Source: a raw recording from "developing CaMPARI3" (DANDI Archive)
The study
CaMPARI is a fluorescent calcium sensor that violet light converts permanently from green to red while calcium is high. It also dims reversibly on binding calcium. To develop CaMPARI3, the authors expressed CaMPARI1 and candidate variants in mice with viral vectors and compared them by two-photon imaging of living visual cortex.

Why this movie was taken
It is one of many recordings for that comparison. Mouse phpV9-3 (P60, sex unknown) carries CaMPARI1 variant 9, delivered by retro-orbital PHP.N-capsid virus. Imaging at 950 nm, 120 µm deep by the recording's name, during visual stimulation of unstored type and timing. Left: fluorescence, darker when calcium rises. Right: same area, fall below each pixel's 85th percentile in this clip, in noise units (1 black, 13 white). Raw frames 1-1800 of 9640, 12 averaged per frame, 0.4 s apart, 0-59.6 s; smoothed in time and space. Scale not recorded; the view is a 172x172 px crop of 512x512. Crop and excerpt were placed to include the clearest local dip in the authors' traces, so not a random sample. Motion and bleaching are uncorrected; noise, movement, bleaching, stray light or vessel shadows can show on the right.

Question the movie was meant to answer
Does this variant's fluorescence change in living cortex during visual stimulation, and if so where and when?

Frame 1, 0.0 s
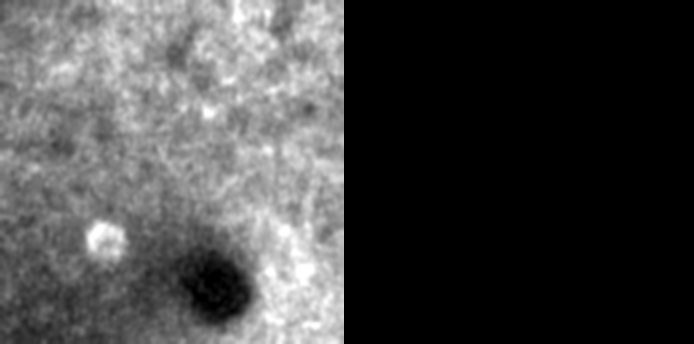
This is living mouse visual cortex, about 120 µm deep and so probably near the layer 1/2 border, where a few cell bodies sit in a dense felt of dendrites and axons. Virus delivered through the blood has made cells produce CaMPARI1 variant 9, whose fluorescent domain is coupled to calmodulin and a calmodulin-binding peptide. When visual input drives a neuron to spike, voltage-gated channels admit calcium. The sensor binds it and dims, then should recover as pumps and exchangers clear the calcium. The experiment asks whether that reversible dimming is detectable here, and in which structures; it does not need the permanent violet-driven conversion.

Sensor fills the neuropil as a fine, mottled glow. One compact cell stands out as a bright ring with a dimmer centre, as expected if the protein is mostly kept out of the nucleus; it is probably a neuron, though shape alone cannot prove that. The large round void beside it is probably a blood vessel cut across, since blood carries no sensor, and vessels overhead may shade the dim tissue nearby.

The dip map is blank, so no calcium-related dimming is detectable yet. The bright cell is consistent with low resting calcium, but brightness also depends on expression.

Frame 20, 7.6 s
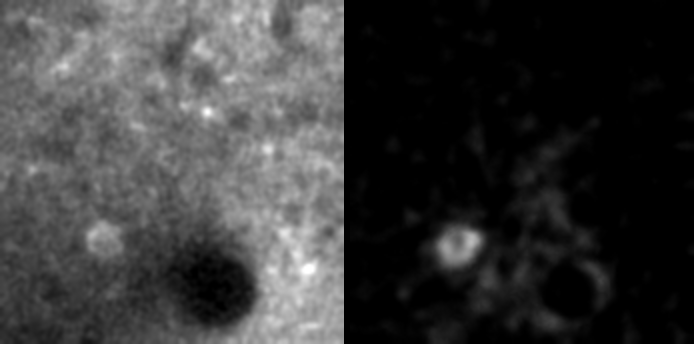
The ringed cell probably mounts a calcium response just after the neuropil does. All sensor-bearing tissue first loses about an eighth of its light together by 1.6 s and then holds steady until 3.6 s, as early bleaching or a settling light source would do, so that loss is not a response. Between 3.6 and 4.8 s neuropil and soma dim together by about a fifth. The neuropil's dip is deepest near 4.8 s and then eases, while the soma keeps dimming until 7.2 s, when it is about a third below its 3.6 s level, and its dip resolves into a ring matching the sensor-filled cytoplasm. Shared synaptic and axonal calcium followed by repeated spiking in this cell, with calcium entering faster than pumps remove it, would explain that order. CaMPARI1 also releases calcium slowly [PMC6202339], so the sensor may stretch the response, although this variant's rate is not given here.

The soma ends about 28% low relative to the neuropil, so shared dimming cannot explain it all. The neuropil's own step is less certain: gratings dim even calcium-insensitive GFP in visual cortex, through blood-flow changes [PMC12119086]. The vessel's clearest wall does move outward here, suggesting dilation or displacement, and its partial rim of lost signal is not neuronal calcium.

The earlier blank map did not prove low calcium: tissue was simply above its reference.

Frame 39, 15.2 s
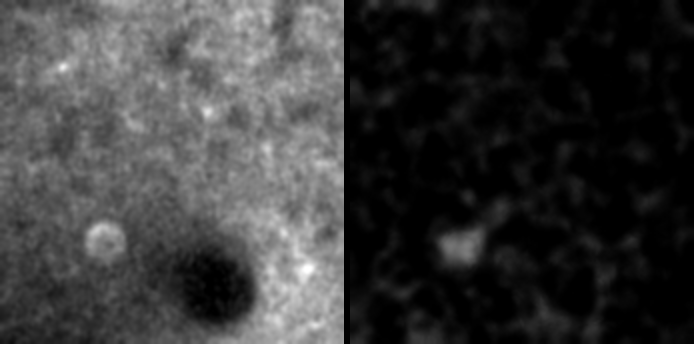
The ringed cell clears only part of its first calcium load, then begins a weaker second response. Its dip lessens slightly by 8.8 s and nearly vanishes by 10.0 s as the soma brightens, so the dimming reverses, as expected when pumps and exchangers lower calcium and the sensor unbinds. However, the whole field brightens at the same time, which empties the dip map early. Relative to the neuropil the soma has recovered only about half of its own loss by 10.0 s and is still some 11% low at 11.6 s, so calcium, or calcium bound to the sensor, probably has not returned to rest. The partial vessel rim disappears too, which suggests a transient diameter change or displacement.

At 11.6–12.4 s neuropil and soma drop together by just over a tenth, about 8 s after the first shared drop. Shared synaptic activity could cause it, but so could blood flow, a global light change or focus. The soma then stays dimmed through 15.2 s, about 19% low relative to the neuropil, while part of the background dip fades, favouring renewed spiking in this cell. A faint extension from the soma may be a proximal dendrite, though it is barely above the surrounding patches.

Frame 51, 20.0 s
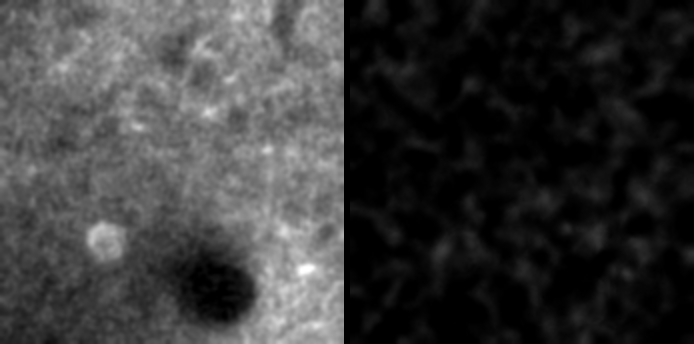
The ringed cell's second calcium response slowly winds down here. Its dip holds through 16.8 s and has weakened by 18.4 s, a decline that fits spiking that slows or stops while pumps and exchangers clear calcium and the sensor unbinds, though the sensor's own release rate may set part of the pace. Recovery is incomplete: relative to the neuropil the soma rises from about 19% low at 15.2 s to 13% low at 18.4 s and 9% low at 20.0 s, so its dip is still the strongest patch of its size even where it looks nearly gone. The background dip fades between 16.8 and 18.4 s, which accounts for part of the brightening.

By 20.0 s a faint haze returns to the neuropil, and the soma dims slightly with it.

Focus has probably drifted a little: some bright puncta fade while others, and ringed outlines in the upper neuropil, sharpen, so drift may contribute to the soma's recovery. Patchy dips along the vessel's edges at 16.0–17.6 s fit wall movement or a small diameter change better than neuronal calcium.

The suggested dendrite at 15.2 s now looks doubtful, because that extension does not persist as one continuous process.

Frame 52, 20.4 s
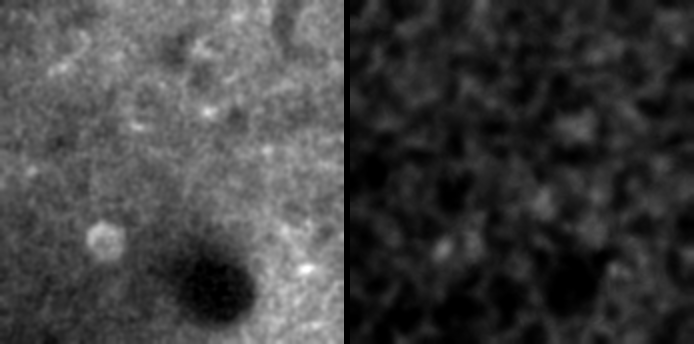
The neuropil as a whole dims slightly within 0.4 s, as the faint haze of 20.0 s strengthens across almost the entire field. A volley of synaptic and axonal calcium entry shared by many processes could do this, but so could a small fall in excitation light or a focus shift. The vessel lumen stays blank, which does not separate these, because blood contains no sensor to dim by any of them.

The ringed cell has not clearly begun a third response: its dip is limited to two weak spots on opposite edges of its cytoplasm, and the soma is still bright. These could be the first calcium rise or slight movement of its outline. The strongest upper-neuropil patch borders a small dark gap and has no clear cell shape, so it is not yet convincing activity.

The weaker edge spot was already faintly present at 20.0 s, so the soma was not entirely free of dip then.

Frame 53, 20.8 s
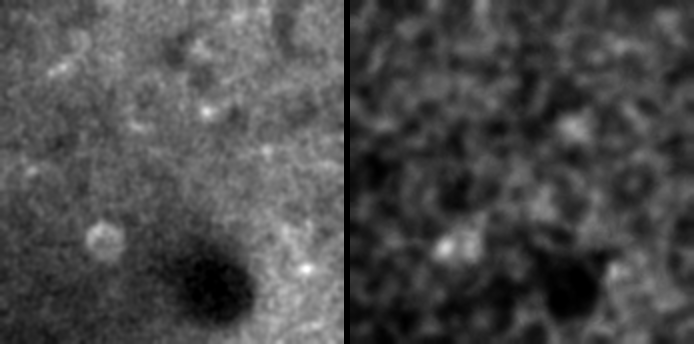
The ringed cell has probably begun a third calcium response. The two weak spots seen at 20.4 s, on opposite sides of its cytoplasm, strengthen together and start to join across the soma, while the cell body dims slightly. A new bout of spiking, with calcium entering faster than it is cleared, would do this. The earlier suggestion of a slight sideways movement now looks weaker, because a shift should dim one edge and brighten the other; a focus change could still dim both.

The neuropil's dip also deepens almost everywhere, so part of the soma's loss may be shared with the field, either through common synaptic and axonal activity or through a fall in collected light. The soma's dip still exceeds its surroundings, favouring some calcium rise of its own.

The upper-neuropil patch grows too, but still has no clear cell outline; it could be active processes or tissue displaced beside the dark gap.

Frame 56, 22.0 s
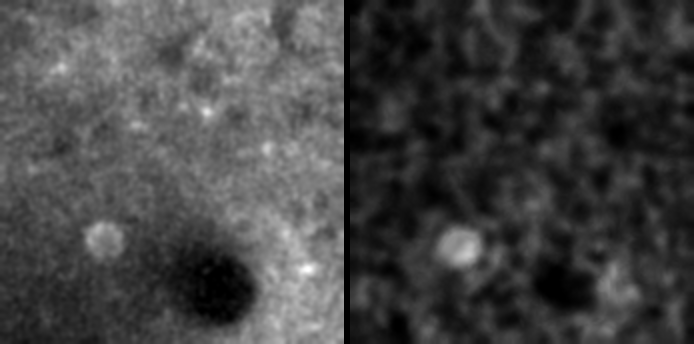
The ringed cell's third calcium response now stands apart from the field. Its dip strengthens through 21.2 s, spreads across the whole cell body by 21.6 s and remains strong, though slightly weaker, at 22.0 s. Meanwhile the neuropil's dip fades almost everywhere after 21.2 s, so falling excitation light or a field-wide dimming cannot explain the soma's signal. Renewed spiking, with calcium entering faster than pumps and exchangers remove it, is the likeliest cause. The small decline at 22.0 s may be the start of clearance, or only the field brightening.

The dip now fills a disc rather than a ring, while the sensor-filled rim stands out less from the centre. Cytoplasm above or below the nucleus could contribute, as could a slight focus change; this does not show nuclear calcium.

The upper-neuropil patch disappears with the general haze, so it was probably not a separate active cell. Tissue beside the vessel keeps a dip, which could be local activity or wall displacement.

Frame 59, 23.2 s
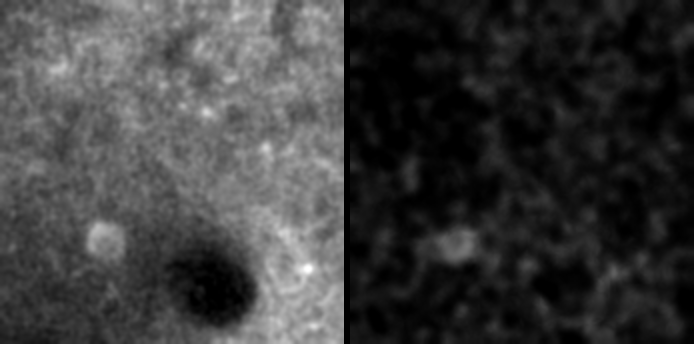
The tissue around the ringed cell recovers, but the cell itself has cleared little of its third calcium load. Its dip weakens steadily from 22.0 to 22.8 s and then changes little. The neuropil brightens almost in step, so most of the soma's brightening is shared: relative to its surroundings the soma is still about 17% low at 23.2 s, against about 21% at its worst. Calcium therefore probably remains raised, or remains bound to the sensor, after the shared dimming has eased. Continued firing, calcium entry still close to removal, or slow sensor release could each hold it there. As the dip shrinks it looks more ring-like at 22.4–22.8 s, which fits a mainly cytoplasmic signal better than the disc at 22.0 s did.

The imaged plane has probably shifted slightly: a looped outline beside the vessel and a small branched process below the soma come into view by 22.8 s, so the pace of brightening is not purely calcium clearance. The dip beside the vessel shrinks to a thin streak along its edge, which now favours tissue displacement over local activity.

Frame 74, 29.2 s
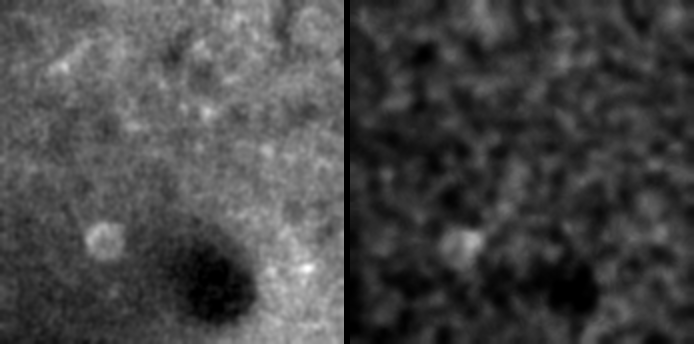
The ringed cell finishes clearing its third calcium load, then probably begins a fourth response. Relative to the neuropil it climbs back from about 15% low at 23.6 s to 5% low at 25.2 s and levels off by 26.8 s, its most complete recovery so far, as expected when pumps restore low calcium and the sensor unbinds. The soma stays bright until 28.0 s.

A faint neuropil dip reappears at 27.6–28.0 s before the soma clearly dims. By 29.2 s the dip is widespread and the soma exceeds it by about a tenth, more strongly on one side, as a slight displacement could cause. Shared dips have now begun near 4, 12, 20 and 28 s, an 8 s cycle. Another recording of this mouse, deeper and also taken from its first frame, dims across its field at almost the same times, so the cycle is tied to the recording's clock rather than to chance drift. In similar CaMPARI recordings, gratings were shown for 4 s with 4 or 8 s of grey between them [PMC9871923]. Repeated visual drive, reaching the neuropil as synaptic and axonal calcium and then making the cell spike, is therefore the likeliest cause, although stimulus times are not stored and stimulus-linked blood flow could add to the dimming.

The blank vessel lumen argues against fading stray light. A thin process and a ringed outline sharpen in the upper neuropil at 29.2 s, so a small focus shift may contribute.

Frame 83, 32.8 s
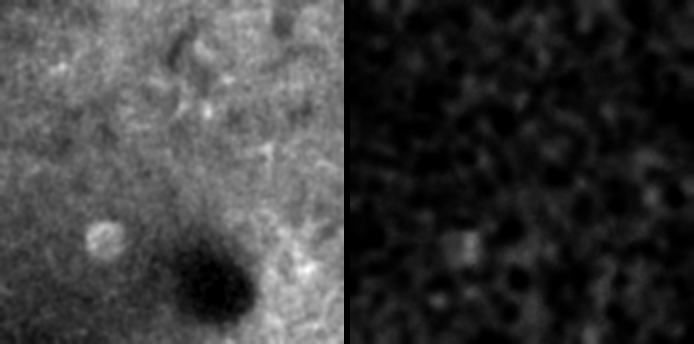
The ringed cell sustains its fourth calcium response for about three seconds, and has barely begun to clear it. Its dip strengthens at 29.6 s, eases at 30.4 s and strengthens again near 31.6 s, but the neuropil rises and falls in the same order. Relative to the neuropil the soma stays a steady 13–14% low from 29.6 to 32.0 s, so the cell probably held one modest calcium plateau rather than two bursts, with entry balancing removal; the double rise belongs to the whole field and could reflect shared input, excitation light or focus. The soma exceeds its surroundings throughout, which supports calcium of its own.

At 32.8 s the soma's dip looks much weaker, mainly surviving on the side facing the vessel. Most of that change is the field brightening, since the soma is still about 12% low relative to the neuropil. Fine processes sharpen across the neuropil at the same time, so a focus shift may add to the apparent recovery. A curved streak in the neuropil at 31.2–32.0 s could be an active process, or tissue displaced beside a darker band.

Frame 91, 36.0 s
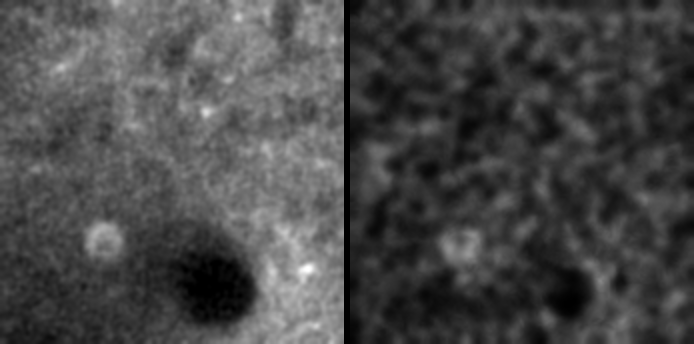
The ringed cell finishes clearing most of its fourth calcium load, then probably begins a fifth response. Relative to the neuropil it recovers to about 5% low by 34.4 s, when the soma looks bright, as expected once pumps lower calcium and the sensor unbinds. A partial ring of dip then forms around its cytoplasm by 35.6 s and strengthens by 36.0 s, while the soma dims to about 12% low. Renewed spiking would explain this.

The neuropil again dims first, in two steps: a small one at 33.6–34.4 s, ahead of the 8 s cycle, and a second from about 35.2 s that deepens through 36.0 s, on the cycle. The first may be unprompted shared activity or a small focus change; the second fits the repeated drive suggested earlier. The order fits synaptic and axonal calcium preceding firing, but the soma begins its own decline between the two steps, so the lead is short. Bright structures register any shared fractional loss more strongly in noise units, so part of the soma's excess may not be its own. However, comparably bright tissue across the vessel loses less, which favours some somatic calcium. The response is still weak.

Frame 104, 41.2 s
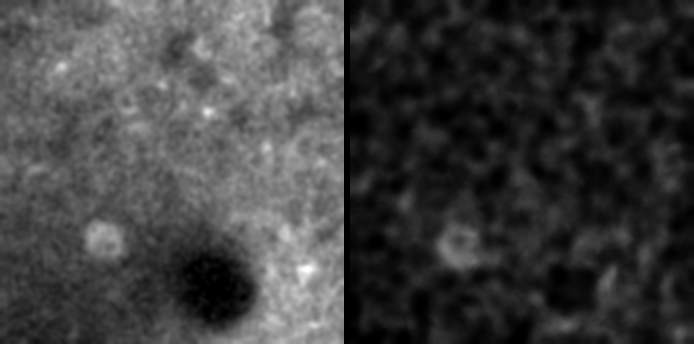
The ringed cell develops its fifth calcium response into a long, strong one, and only its clearance's beginning is seen here. Its dip spreads across the soma by 36.8 s and keeps growing to a plateau at 38.8–40.0 s, when the soma is about 22% low relative to the neuropil. The dip fills the cell body at 38.4–39.2 s and becomes a clear ring from 40.0 s, while the raw rim loses contrast with the centre. Repeated spiking, with calcium entry matching or exceeding removal for several seconds, would explain this plateau. The late ring fits a loss mainly in the cytoplasm; while the dip was a disc, the centre lost nearly as large a fraction, which cytoplasm above and below the nucleus could cause.

By 41.2 s the ring is fainter, but the cell is still about 17% low, so pumps and exchangers have only begun to gain on entry.

The neuropil's dip is strongest near 36.4 s and eases slightly afterward while the soma's grows. This resolves the doubt at 36.0 s: a shared loss of light cannot account for most of the response. The sequence fits synaptic drive outlasted by the cell's firing, though that link is a guess. Ringed outlines in the upper neuropil sharpen again by 41.2 s, so a focus shift may hasten the apparent recovery. Dips beside the vessel change position, favouring wall movement over local activity.

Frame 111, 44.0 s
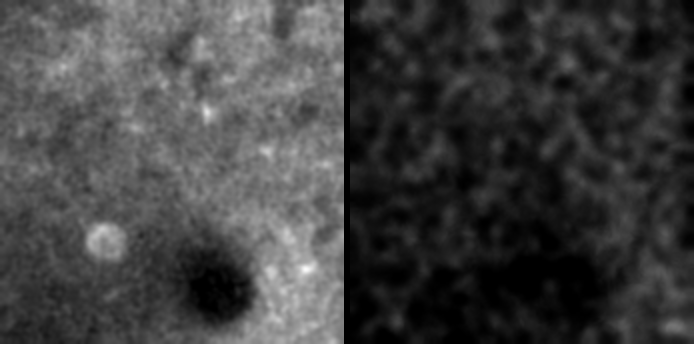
The ringed cell finishes clearing its fifth calcium load. Its dip lingers as a ring through 41.6 s, breaks up by 42.0 s with the most left along one edge of the cytoplasm, and is almost gone by 43.2 s, when the soma is within about 5% of its resting brightness relative to the neuropil. Pumps and exchangers restoring low calcium, with the sensor unbinding, would explain this. The field also brightens between 42.0 and 43.2 s, so the last step is partly shared.

By 44.0 s a faint dip returns to the upper neuropil and the tissue beyond the vessel. The soma loses a similar fraction of its light, so this first step does not separate shared calcium from weaker excitation, focus or blood flow. Focus has probably moved a little, because upper puncta and ringed outlines fade as the soma's rim becomes clearer. The drop comes 8 s after the one near 36 s, so it keeps the cycle of the earlier rounds and is more likely driven by the stimulus than by drift alone.

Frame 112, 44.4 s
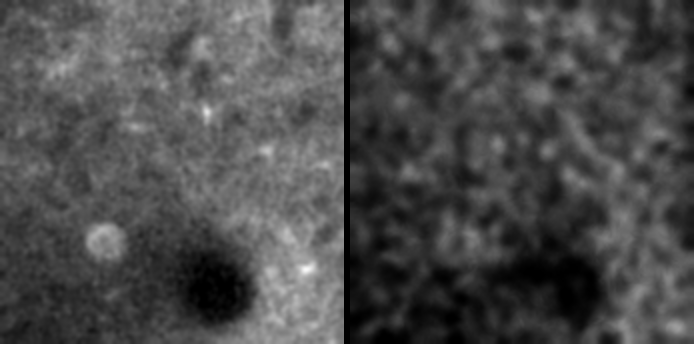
The neuropil enters another shared dimming, the sixth, within 0.4 s: the faint dip of 44.0 s strengthens across the upper tissue and beyond the vessel. As before, shared synaptic and axonal calcium entry would explain it, but weaker excitation or a focus change could too.

The ringed cell may be starting its own response, since a weak, patchy dip now covers its position and its rim stands out less from the centre. That dip is no stronger than many neuropil patches, so firing is not established. If the soma is following, the neuropil has again led.

A thin, bent streak of dip between the upper neuropil and the vessel, already faint at 44.0 s, strengthens along the same path. Its persistence and length suggest a dendrite or axon segment taking up calcium, or one leaving focus. No matching process is clear in the fluorescence, and nothing links it to the ringed cell.

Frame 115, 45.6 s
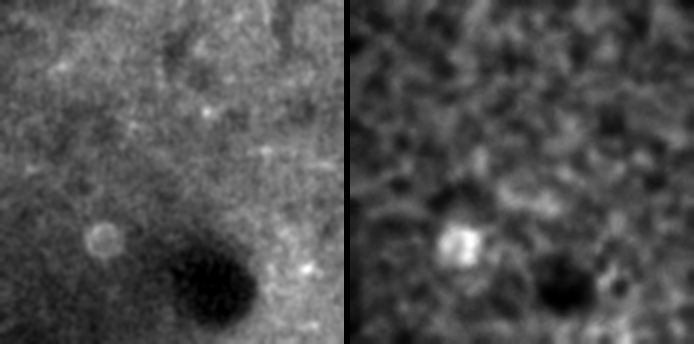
The ringed cell has probably begun its sixth calcium response, which settles the doubt at 44.4 s. Its dip climbs quickly through 44.8 and 45.2 s and is strongest at 45.6 s, especially on the vessel-facing side, while the raw soma dims. The neuropil's dip does not grow to match and eases across much of the upper tissue, so weaker excitation cannot explain the cell's loss. Repeated spiking, with calcium entering faster than it is cleared, fits best, and the neuropil has again led.

Focus probably moved as well: the soma changes from a nearly filled disc to a thin rim around a dimmer centre, as if the plane now cuts more of the nucleus, so some of the central loss may not be calcium. The vessel's dark profile looks slightly wider and the tissue beside it gains dip, suggesting dilation or displacement. The bent streak breaks up by 45.2 s, weakening the case for an active dendrite or axon.

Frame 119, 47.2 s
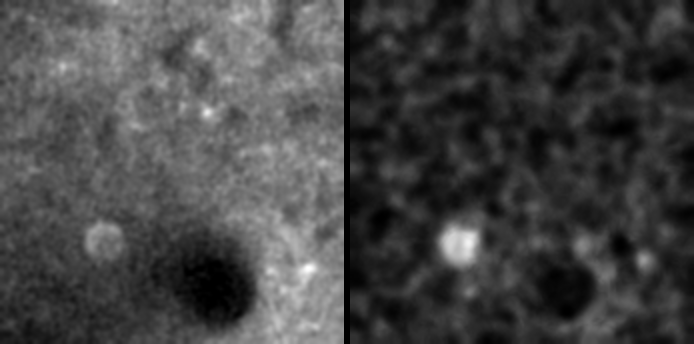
The ringed cell carries its sixth calcium response to a peak, then begins to ease with its surroundings. From 45.6 s the cell's dip grows to a maximum around 46.4–46.8 s, when the soma is about 26% low relative to the neuropil, while the neuropil's dip stays nearly level until 46.4 s. A field-wide loss of light cannot produce that difference. Continued spiking probably keeps calcium entry ahead of removal after the shared input has stopped growing. By 47.2 s the neuropil's dip has faded by roughly a third and the soma has brightened a little too, so the slight easing of the cell's dip is partly shared and may also be the start of clearance.

The rim and the centre lose similar fractions of their light, so the dip fills a disc. Cytoplasm above and below the nucleus could explain that, and a ringed outline sharpening in the upper neuropil suggests that a small focus shift contributes.

A band of dip between the soma's upper margin and the vessel is clear at 45.6–46.4 s. It lies closer to the vessel than the bent streak of 44.4 s, so it is probably a different structure, an active process or displaced tissue. It fades with the neuropil while the soma stays dimmed, giving no sign that it belongs to this cell.

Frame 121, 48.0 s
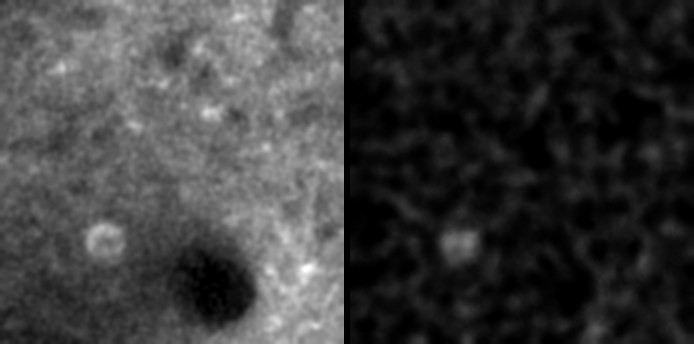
The ringed cell is starting to clear the calcium from its sixth response, which confirms that the slight easing at 47.2 s included the start of recovery. Its dip falls through 47.6 s and looks much weaker by 48.0 s, while the soma brightens and its rim stands out again from the dimmer centre. Relative to the neuropil the soma moves from about 26% low at its worst to 16% low, so roughly two-fifths of its own loss has been recovered. Spiking has probably slowed or stopped, so pumps and exchangers outpace entry and the sensor unbinds, most visibly in the sensor-rich cytoplasm.

The neuropil's remaining dip fades to little, so the rest of this brightening is shared. The soma's residue remains well above its surroundings, which suggests that its calcium, or the calcium still bound to the sensor, has not fully returned to baseline. Puncta in the upper neuropil change in sharpness, so a small focus shift may hasten the apparent recovery and restore the rim.

The spots beside the vessel fade with the background, giving no sign of separate activity there.

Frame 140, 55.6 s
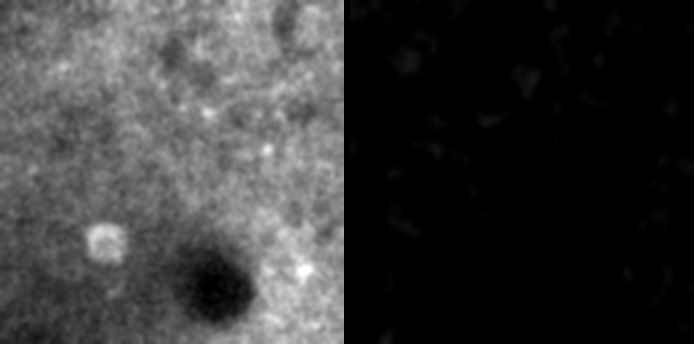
The ringed cell finishes clearing its sixth calcium load, then probably gives a weak seventh response to the next shared input. Its residue holds through 49.2 s, about 14% low relative to the neuropil, and is gone by 51.2 s, as expected when pumps restore low calcium and the sensor unbinds. A faint neuropil dip returns at 51.6–52.0 s, 8 s after the last onset. The soma at first dims no more than the neuropil, but keeps dimming while the neuropil recovers, and at 53.2–53.6 s it is about 10% low relative to it, a little more than any comparable patch elsewhere. It is back to rest by 55.6 s. The loss includes the cell's centre but is strongest toward the vessel, where a thin streak also crosses the edge, so slight displacement contributes and confidence is low. If it is calcium, this round made the cell fire much less than the last, as a less preferred stimulus or adaptation might.

By 55.6 s almost the whole field exceeds its reference. The tissue has also moved: the image is displaced and the vessel's profile narrows sharply from 54.8 s. The bright field may therefore reflect a new focal plane or a changed vessel as much as low calcium; bleaching would do the opposite. Softer puncta and the reappearing process below the soma fit that movement.

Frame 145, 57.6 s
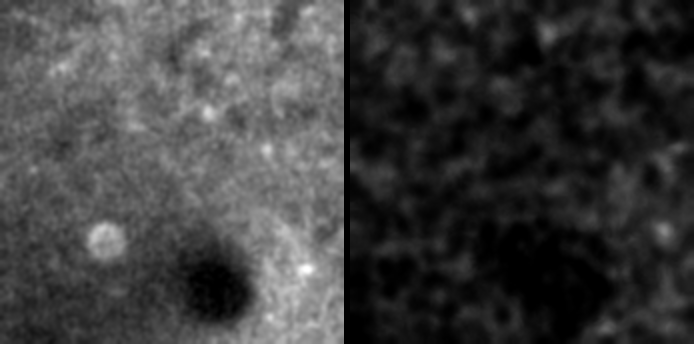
The neuropil dims together again, probably for the eighth time, but tissue movement is now the likelier cause, and the ringed cell has not clearly responded. After almost no dip through 56.4 s, a faint patchy one appears at 56.8 s, spreads across most of the tissue by 57.2 s and deepens slightly by 57.6 s. It comes only about 5 s after the last onset and so falls outside the 8 s cycle of the earlier rounds. Synaptic and axonal calcium entry shared by many processes, unprompted by the stimulus, remains possible.

Movement accompanies it. The tissue is at its largest displacement of the movie so far, and the vessel's dark profile is narrowest near 56.4 s, then widens again as the field dims. The soma changes from a ring to a more even disc by 56.4 s, and the process below it fades while a looped outline sharpens in the upper neuropil. The vessel may itself have constricted and relaxed, shifting the tissue beside it, or the whole plane may have shifted. The soma dims slightly, yet its dip does not exceed the surrounding patches, so firing is not established.

A compact spot beyond the vessel dips most, from 57.2 s. It could be a local calcium rise in a process, or a bright structure leaving focus.

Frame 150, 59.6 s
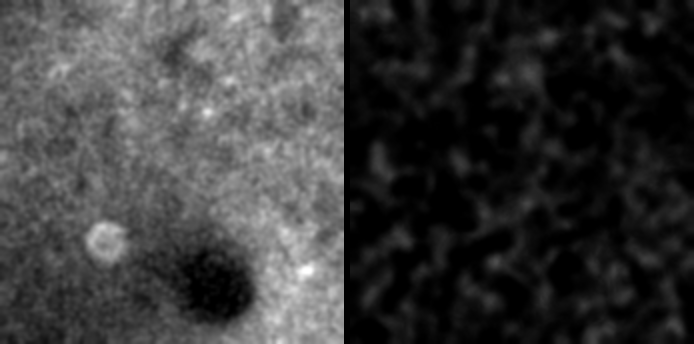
The neuropil recovers from its latest shared dimming, and the ringed cell ends the clip without another clear response. The haze holds through 58.0 s, thins by 58.4 s and is mostly gone by 59.2 s, as the vessel's profile returns to its usual width. That timing fits tissue returning to its former position at least as well as calcium being cleared from many processes. The cell stays bright. A small dip touches mainly its lower edge at 58.0–58.4 s, when the soma is at most 7% low relative to the neuropil and no lower than ordinary patches, then fades without spreading around the cytoplasm, so slight displacement is likelier than firing. Its rim sharpens again by 59.2 s, which supports a shift of focus.

The compact spot beyond the vessel fades with the neuropil, giving no evidence of independent activity. A brief arc of dip beside the sharpening dark gap at 58.8 s fits tissue moving through focus.

Overall, this variant probably reports reversible calcium rises: the soma dimmed beyond its surroundings and recovered six times, with a weak seventh near 53.6 s. These rounds follow an 8 s cycle, as a repeating stimulus would produce, but without stimulus times the movie alone cannot prove that vision drove them.

